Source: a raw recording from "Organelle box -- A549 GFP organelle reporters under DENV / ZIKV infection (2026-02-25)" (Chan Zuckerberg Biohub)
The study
Live A549 human lung adenocarcinoma cells, each well carrying one GFP-tagged organelle marker, were imaged in 3D on a spinning-disk confocal in two uninfected wells, a Dengue-virus well and a Zika-virus well. The collection allows organelle reporters to be compared across these conditions. For this marker there are 18 uninfected, 9 Dengue and 9 Zika fields.

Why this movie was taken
It is one uninfected control field, well A2; nobody chose it for what it shows. Left: GFP-tagged MAP1LC3B, a marker for autophagosomes, as the archive's maximum projection (it may not span the cells' whole depth), gamma 0.7, with fixed contrast; the brightest parts can saturate. Right: label-free phase of the same field, one plane, reconstructed from brightfield. Scale 0.352 µm per pixel. There are only 4 frames, at 0, 6, 12 and 18 h after the first frame, so cells can move, divide or detach unseen between frames. No virus was added to this well. Bleaching, drift and focus are not corrected. Machine-predicted nucleus and membrane channels are not shown. Fields of one well may overlap and are not independent replicates.

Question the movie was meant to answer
Without virus, how are the MAP1LC3B signal and the cells' shape, number and position arranged, and do they change over 18 h?

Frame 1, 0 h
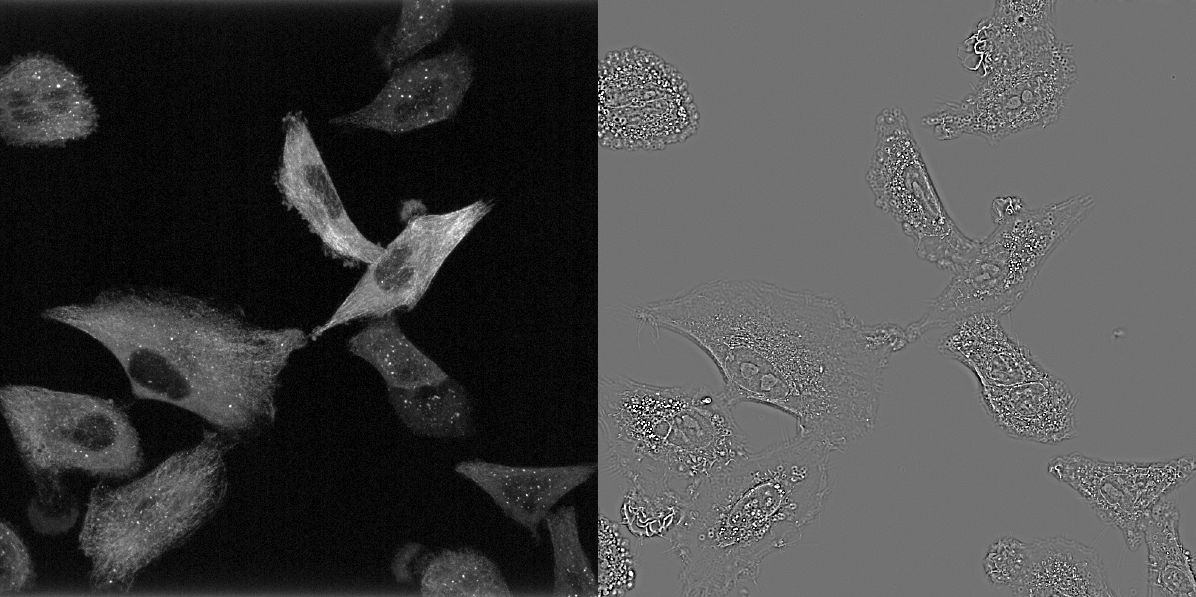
These A549 cells carry GFP-tagged MAP1LC3B, which normally divides between a soluble cytosolic pool and a lipid-bound pool. During autophagy, a ubiquitin-like conjugation system attaches LC3B to phosphatidylethanolamine on growing autophagosome membranes, where it helps recruit cargo; fusion with lysosomes then degrades the contents and the LC3B trapped inside. Dengue and Zika viruses are known to engage this pathway, so this virus-free field shows how much the marker and cells vary on their own.

At the start, the cells are sparse and adherent, some spread broadly, others spindle-shaped or touching in small groups. Most of the reporter is diffuse in the cytoplasm, suggesting a largely unconjugated pool. In the brighter cells the nuclei are clearly depleted, unlike COS-7 and HeLa cells, where soluble EGFP-LC3 is enriched in the nucleus [PMC2843706]; here something, perhaps binding to microtubules or large complexes, probably holds LC3B in the cytoplasm. Scattered puncta in many cells are probably autophagosomes or autolysosomes, consistent with basal autophagy, although aggregates could look similar. They stand out in the dim adjoining pair below the bright spindle cells, partly because the diffuse background there is low. In the spindle cells and several spread cells, LC3B also lies along fine fibres, probably microtubules, which LC3 is known to bind. Reporter level thus differs widely between neighbours without virus. Puncta in one frame cannot distinguish rapid autophagosome formation from slow clearance.

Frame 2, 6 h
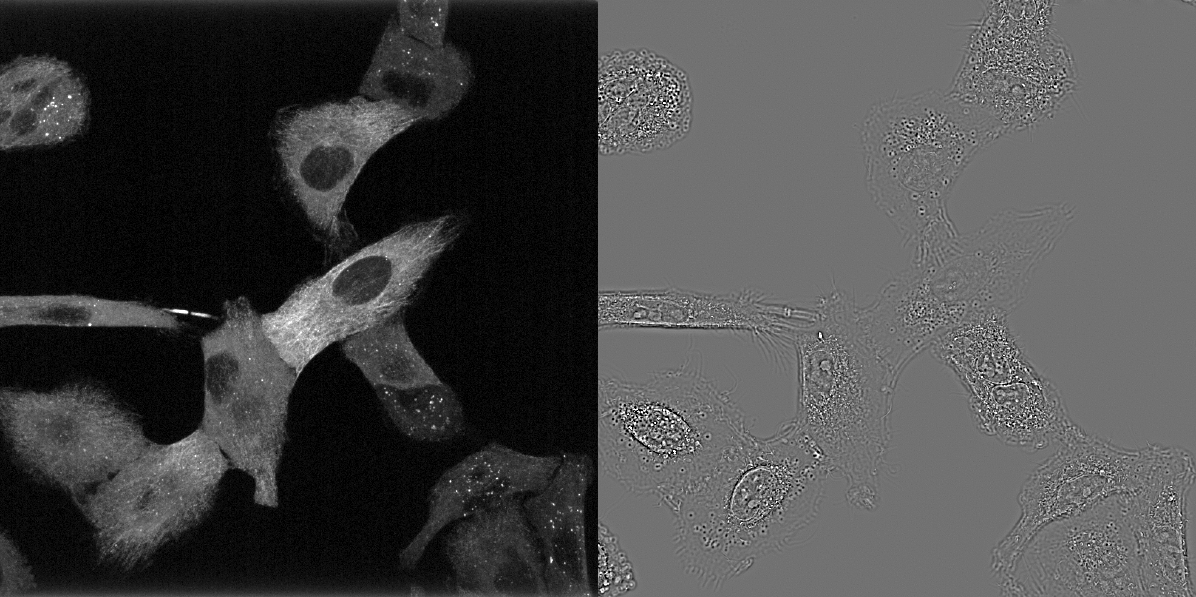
The sparse virus-free cells keep migrating and reshaping, and one has almost certainly divided. The large spread cell is gone; its place is flanked by a long, narrow cell and a compact one of similar reporter level. Between them lies a very bright, thin rod about 13 µm long, split by a dark gap, and the label-free image shows a tube with a swelling at that gap. This is an intercellular bridge: dense microtubule bundles flank the midbody, and GFP-LC3B probably coats them, fitting its fibrous pattern elsewhere. Mitosis itself fell between frames, but a midbody-like swelling makes a chance contact with a cell that migrated in unlikely.

The two bright former spindle cells have flattened, each spreading over roughly one and a half times its earlier area, and the upper one now touches the dim cell above, while their LC3B still follows fine fibres. The dim pair stays in place and keeps its puncta, most obvious in the lower cell. Such persistence fits ongoing basal autophagy, but six-hour sampling cannot show whether these are the same vesicles or replacements.

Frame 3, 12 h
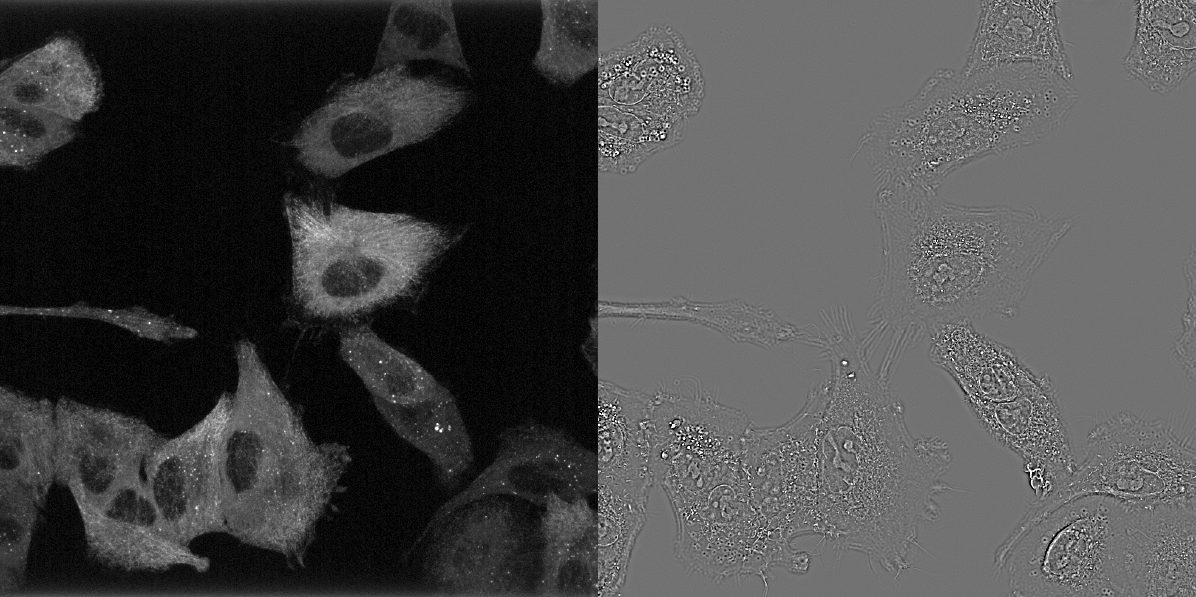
The probable daughters are completing their separation: the bright LC3B rod is gone and their bodies have drawn apart, but the label-free image still shows a fine strand reaching from the long cell's tip to the compact cell. The bridge has therefore probably lost its dense microtubules while a thin membrane remnant or retraction fibre persists. In HeLa cells the microtubule cut and the membrane cut are separate events, with ESCRT-III recruiting the microtubule-severing enzyme spastin and scissioning the membrane [PMC10908825]. The compact cell has spread against its neighbours with a ruffled free edge. Four nuclei now lie in this connected cluster where three lay before, so a division or an arrival has added one.

The brightest cell has let go of the compact cell and broadened; its LC3B fibres seem to fan out from beside the nucleus, as microtubules do from a centrosome. The moderate cell above it, apparently the former upper spindle cell, has lost over a third of its reporter signal, so expression level is not fixed. Fine puncta beside the nucleus of the compact cell's neighbour may simply be better projected, because that nucleus was hidden six hours earlier. The dim pair keeps its puncta, some now gathered in one large clump in the lower cell, whereas the dim cell at the upper edge shows almost none. Basal autophagy thus varies by cell, with no shift across the field.

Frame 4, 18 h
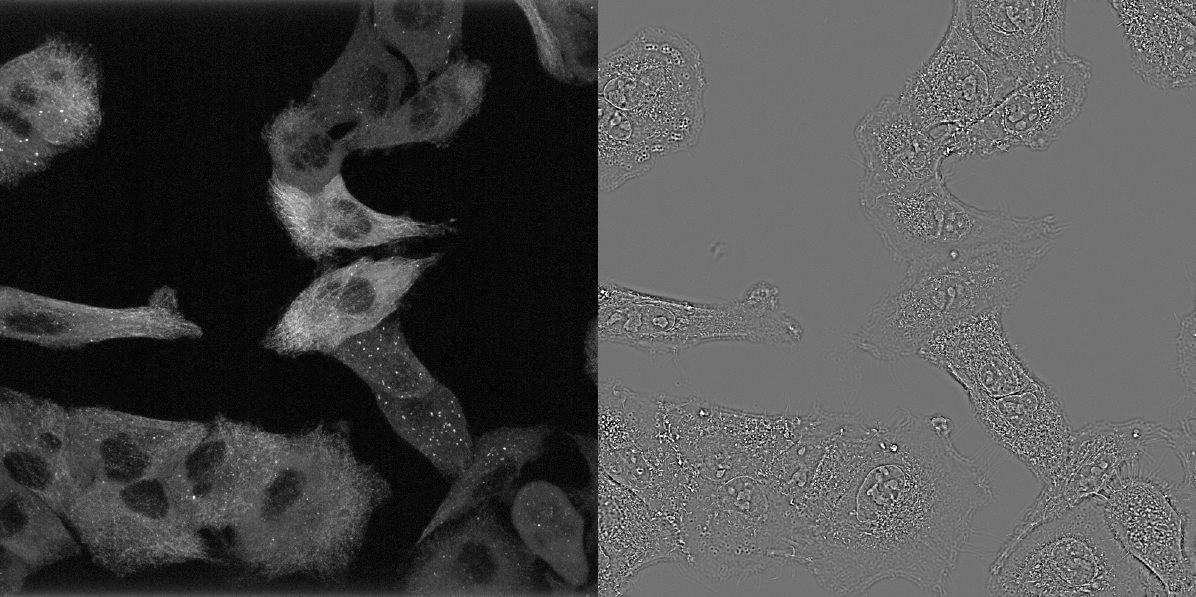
The virus-free cells are still proliferating, most clearly where the brightest cell was: two smaller cells with similarly high LC3B now lie side by side, their tapered ends pointing the same way. They are probably its daughters, having split its cytoplasm and inherited its reporter level, though mitosis fell between frames. Above them, the moderate cell has likewise given way to two smaller cells that share its total signal almost equally, so it too has probably divided. The two dim cells beside them need no division, since two dim neighbours occupied this edge earlier and one could have moved out of view and back. At the lower edge, a smooth oval cell has LC3B spread through its whole body with no clear nucleus; it may be rounding for mitosis or simply be thick and loosely attached, as no chromosome plate is visible.

LC3B fibres in the probable daughters and along the now thicker long cell suggest reassembled or aligned microtubules. The fine strand between the long cell and the lower cluster is gone, so the earlier pair is now fully apart. That cluster has withdrawn its pointed extension and flattened into a broader sheet.

The dim, puncta-rich pair has lost its large bright clump, and its lower cell now holds more bright scattered puncta, perhaps because the clump dispersed. Autophagic structures are therefore probably redistributed or turned over locally, with no clear field-wide LC3B shift over 18 h.

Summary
LC3B normally cycles between a soluble cytosolic pool and a lipid-bound pool on autophagosomes, which deliver cargo to lysosomes. In these virus-free A549 cells, most GFP-LC3B stayed diffuse for 18 h and was depleted from the nuclei of the brighter cells, though less clearly in the dim ones. Puncta in many cells are probably basal autophagosomes; GFP usually dims in acidic autolysosomes, though aggregates remain possible. At 0 h the cells were sparse, either spread or spindle-shaped, with very different reporter levels. By 6 h the spindle cells had flattened, and the large spread cell had been replaced by a long cell and a compact cell joined by a bright, gapped rod with a midbody-like swelling, almost certainly an intercellular bridge. By 12 h the bright rod was gone but a fine strand still spanned the gap; by 18 h that too was gone. By 18 h two similarly bright cells occupied the brightest cell's place and two moderate cells replaced the moderate one, probably daughters in both cases, and the lower cells formed a broad sheet. The dim pair stayed together and kept its puncta, although a large clump seen at 12 h had gone by 18 h.

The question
Partly answered. All four frames show mostly diffuse LC3B, sparse puncta and, in some cells, fine fibres, with large differences between neighbours. Typical signal within cells drifted down only about 10%, no clear field-wide shift, while the area covered by cells grew from about 29% to 45%. Individual cells changed more: the former upper spindle cell apparently lost over a third of its signal between 6 and 12 h, and dim cells at the upper edge lost most of their puncta by 12 h, although cell identity there is uncertain. Cell shape and position changed at every interval. Crowding came from probable divisions, spreading and arrivals at the edges; no chromosome plate was caught, and one rounded cell at 18 h could be mitotic or merely thick. Puncta counts depend on threshold, and six-hour gaps, projection depth, focus and bleaching limit comparison. Steady puncta do not measure autophagic flux, and one field cannot define the uninfected range.

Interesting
1. LC3B follows fine fibres, most clearly in the brightest cells (all frames), and saturates the display in the bridge at 6 h. Soluble EGFP-LC3 is enriched in the nucleus in COS-7 and HeLa cells [PMC2843706], so its nuclear depletion here may reflect retention on microtubules or in large complexes, perhaps favoured by overexpression. Confidence: moderate for fibres, low for the cause of depletion. Test: co-image tubulin, add nocodazole, and compare a non-lipidatable G120A mutant and endogenous LC3B.

2. The dim pair stays puncta-rich without visible division throughout, while neighbours probably divide and other dim cells lose puncta. More LC3B may be membrane-bound there, clearance may be slow, or low diffuse background may simply expose puncta. Confidence: high that puncta persist, low about the cause. Test: count puncta against total GFP, use a tandem RFP-GFP-LC3 reporter with and without bafilomycin, and add a cell-cycle reporter.

3. Probable daughters have similar reporter levels (one pair at 6 h, two at 18 h, within about 10%), suggesting that cell-to-cell differences are partly inherited, although one cell's apparent dimming shows that levels also drift. Neighbouring cells would then not be independent samples when compared with infected wells. Confidence: moderate for the pairs, low as a general rule. Test: track lineages every 5–10 minutes and compare sisters with unrelated neighbours.

